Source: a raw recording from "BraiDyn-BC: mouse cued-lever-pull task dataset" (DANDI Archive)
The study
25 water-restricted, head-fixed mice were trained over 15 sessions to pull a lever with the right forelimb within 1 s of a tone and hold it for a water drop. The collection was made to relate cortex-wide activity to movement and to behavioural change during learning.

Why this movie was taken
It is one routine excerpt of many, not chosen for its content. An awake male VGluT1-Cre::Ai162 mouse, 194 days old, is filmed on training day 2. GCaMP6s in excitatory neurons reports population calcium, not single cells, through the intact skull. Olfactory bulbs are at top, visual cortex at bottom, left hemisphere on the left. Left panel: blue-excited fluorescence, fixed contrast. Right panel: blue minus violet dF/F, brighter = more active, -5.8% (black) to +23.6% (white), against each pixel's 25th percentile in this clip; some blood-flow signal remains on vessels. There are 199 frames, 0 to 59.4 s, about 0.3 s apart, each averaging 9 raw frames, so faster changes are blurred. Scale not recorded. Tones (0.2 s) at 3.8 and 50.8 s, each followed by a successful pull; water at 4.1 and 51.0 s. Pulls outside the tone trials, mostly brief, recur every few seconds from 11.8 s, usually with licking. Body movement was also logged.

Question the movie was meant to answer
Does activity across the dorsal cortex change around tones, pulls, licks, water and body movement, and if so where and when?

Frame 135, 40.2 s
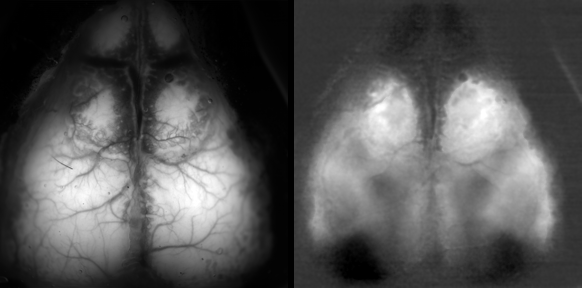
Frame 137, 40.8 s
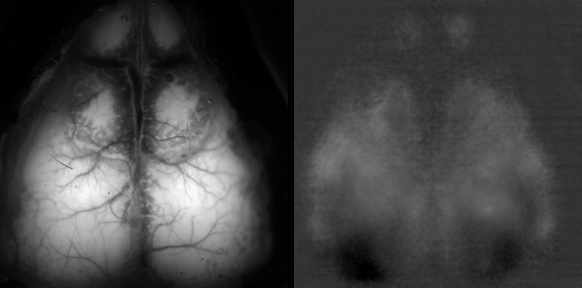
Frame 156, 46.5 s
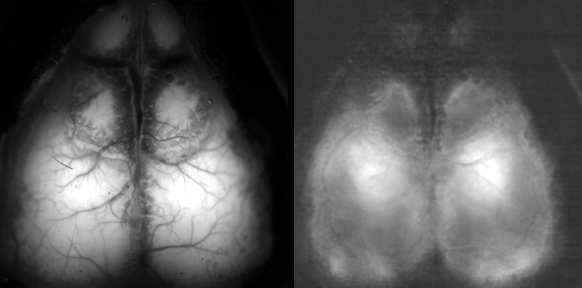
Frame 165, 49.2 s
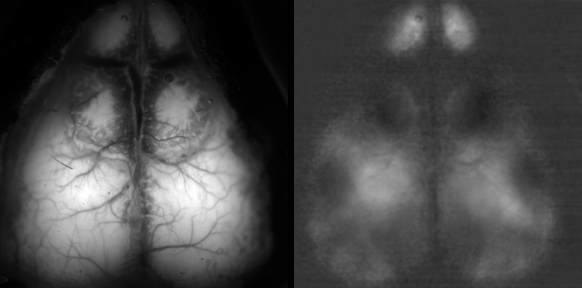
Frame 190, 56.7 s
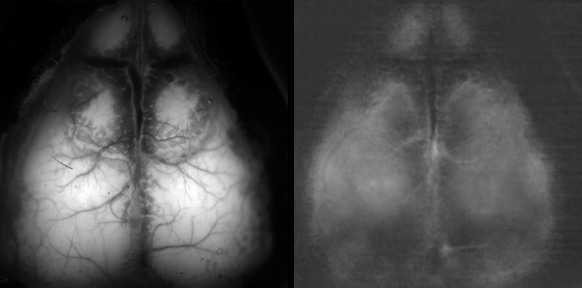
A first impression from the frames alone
Small mirrored low spots form in central cortex just before pulls, where movement activity is strongest afterwards. Seen: at 42.3 s (pull logged at 43.0 s) and 50.7 s (pull at 50.8 s) two compact, round, nearly symmetric dips stand out in otherwise quiet central cortex. They are much smaller than the frontal and lateral troughs. A left-sided spot is also visible at 20.1 s (pull at 20.2 s), and lower central patches persist inside the frontal surges at 33.3 and 40.2 s. The same territories become islands of activity during several later waves. Inference: this could be focal suppression of limb or trunk cortex during movement preparation or postural stilling, with release once feedback arrives. Alternatively it is a local after-dip: central cortex had been driven until about 49 s, although there was little central drive just before 42.3 s. The notes mention these lows only in passing and do not treat them as a recurring pre-movement feature.

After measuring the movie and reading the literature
Central cortex spots dim before lever pulls
In head-fixed mice, a matching pair of small spots in the centre of each half of the brain, perhaps the hindlimb or trunk area, often dims more than its surroundings while the mouse waits to pull a lever, mostly because activity there swings more widely than next door.

Tests that limit the claim come first. Only 16 of 54 isolated pulls in five awake movies had a bilateral dip in the preceding 1.2 s; 10.1 were expected by chance (p=0.021). After removing what the surrounding ring predicts, the spot was low before 31 of 54 pulls (p=0.21). Its link to body movement is shared with its surroundings and vanishes when they are accounted for. Hindlimb identity, stillness as a cause, and inhibition could not be tested.

What is seen is real. Two round mirrored patches dip about 2-2.7% dF/F below their ring at 42.3-42.9 and 50.4-50.7 s. Uncorrected blue shows smaller dips, and opposite inferred violet deepens the corrected map. There is no image shift or fluorescence ceiling. The example at 20.1 s is weak and left-sided, and 33.3 s is mostly left.

The local low before pulls recurs in all five movies on average, and is lower than at 92-100% of mirrored control positions. The three mice differ: bilateral dips precede some pulls in two, and none of seven in the third. The sites in the two other mice were chosen by high variance, which favours this result.

The simplest biology is that this patch swings further than its neighbours: brighter after movement, darker during the wait. Ring activity explains 96-97% of its variance with slope about 1.2. Pulls follow quiet pauses, which the task itself encourages, so such a patch is naturally darkest before the next pull. The per-clip percentile baseline and violet subtraction can exaggerate this; temporal averaging blurs onset.

Two things are not settled by that account. First, matched for time since the last pull, contrast was lower near the next pull in three movies, but slightly higher on day 1 and untestable in one. Second, in 8 of 37 dip events the surrounding cortex was active while the spots lagged; 6 of the 8 overlapped a pull. On day 1 almost the whole cortex lights up around the pull at 24.5 s while two central discs stay dark. Limb or trunk cortex left out of a forelimb and licking movement would look like this, but that is inference. Neither release at the pull nor an after-dip is supported.

The source paper plots pull-aligned activity for one session, but no passage read mentions these spots. PMC9671502 already reports a negative pre-pull phase, prominent limb cortex and reduced movement before self-initiated pulls. What remains is the compact mirrored shape and the islands inside surges. Separating them from gain needs full sessions with 30 Hz load, video and area masks.

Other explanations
1. Focal suppression of limb/trunk cortex before the pull (about 0.2). For: 16/54 pulls against 10.1 expected, p=0.021; within low-load gaps contrast was lower near the pull in 24 of 29, p=0.0002; matched for time since last pull, near was below far in 3 movies (-1.44, -0.32, -0.53). Against: the reverse on day 1, where the dips look strongest (+0.16), and not testable in GC#61; gap pairing is confounded by decay, since 'near' is always later; gain residual 31/54; dip depth does not predict the post-pull response (rho 0.40, -0.37, -0.18, 0.30 not significant; 0.75, p=0.05, n=7); some holes persist through onset instead of releasing; a day-1 dip from 57.6 s began 1.6 s before a tone at 59.2 s.

2. Local stillness signal of hindlimb cortex (about 0.1 as an explanation of the local dip beyond gain). For: 61 of 80 bilateral dip frames fall in low-load bins, which hold 37-54% of frames. Against: partial correlation with load about zero; 3-27% of control positions follow load as well or better.

3. After-dip of earlier drive (about 0.05). For: 50.4 s follows drive to 49 s. Against: 42.3 s follows an under-recruited spot; no movie shows a significant negative relation to previous peak.

4. Blood-flow subtraction (about 0.05). For: violet deepens the dip; right-side blue dip at 42.3-42.9 s is only -0.7 to -0.9; spots lie on the brightest skull. Against: blue alone shows holes on both sides at 40.2 s (-3.2/-2.4) and day 1 frame 82 (-7.0/-4.6).

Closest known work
PMC9671502 (opened by passages): wide-field calcium during self-initiated lever pulls in head-fixed mice. A single negative ('inhibitory') phase from about 5 s before rewarded pulls; limb somatosensory cortex generally the most informative area, with high-amplitude pre-pull oscillations; fewer body movements before pulls. Same: pre-pull low in limb cortex, large swings, stilling, 3 s lockout. Different: area averages with upper-limb examples. Left as new: a compact mirrored central disc, and its darkness inside some surges.

PMC8285666 (opened by passages): transient, causally tested suppression of tongue-jaw cortex while licking is withheld. Same: focal body-part suppression before action. Different: orofacial, cue-evoked, confirmed with spikes.

PMC10097678 (abstract only): forelimb proprioceptive cortex mapped by wide-field imaging; background.

PMC10120783 (abstract only): wide-field imaging of self-initiated and motor-driven locomotion; background.

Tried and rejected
- My first explanation, that the local dip tracks body stillness, was narrowed: the load link is shared with the ring and vanishes once ring activity is removed.
- Pre-pull contrast against circular shift: p <0.001, 0.015, <0.001, 0.02, 0.053. Regression on time since the pull gave mixed signs for nearness (-1.29, -0.07, 0.58, -0.73, 0.73).
- Pooled low-load frames: dips in 17/76 within 0.7 s of the next pull, 17/169 at 0.9 s or more; frames are not independent. By gap, dip near only 4, far only 2.
- After-dip and depth-predicts-rebound: no consistent relation.
- Motion, ceiling and violet-only origin checked.
- Limits: the main spot was chosen because it dips; spots in GC#63 and GC#61 are local variance maxima, which favours high gain; right-panel values reach the display floor on day 1, so depth is underestimated. Averaging 9 raw frames (0.3 s) blurs onset and can move activity across a pull onset by up to one frame, but cannot create mirrored discs. The 25th-percentile baseline of a 1 min clip makes high-variance areas look lower in troughs, so it can exaggerate dips below zero. Violet subtraction exaggerates depth. The 1 min excerpts give 7-15 isolated pulls each.
- Not possible here: separate violet movie, 30 Hz load, body video, area masks, inhibitory-cell signal.

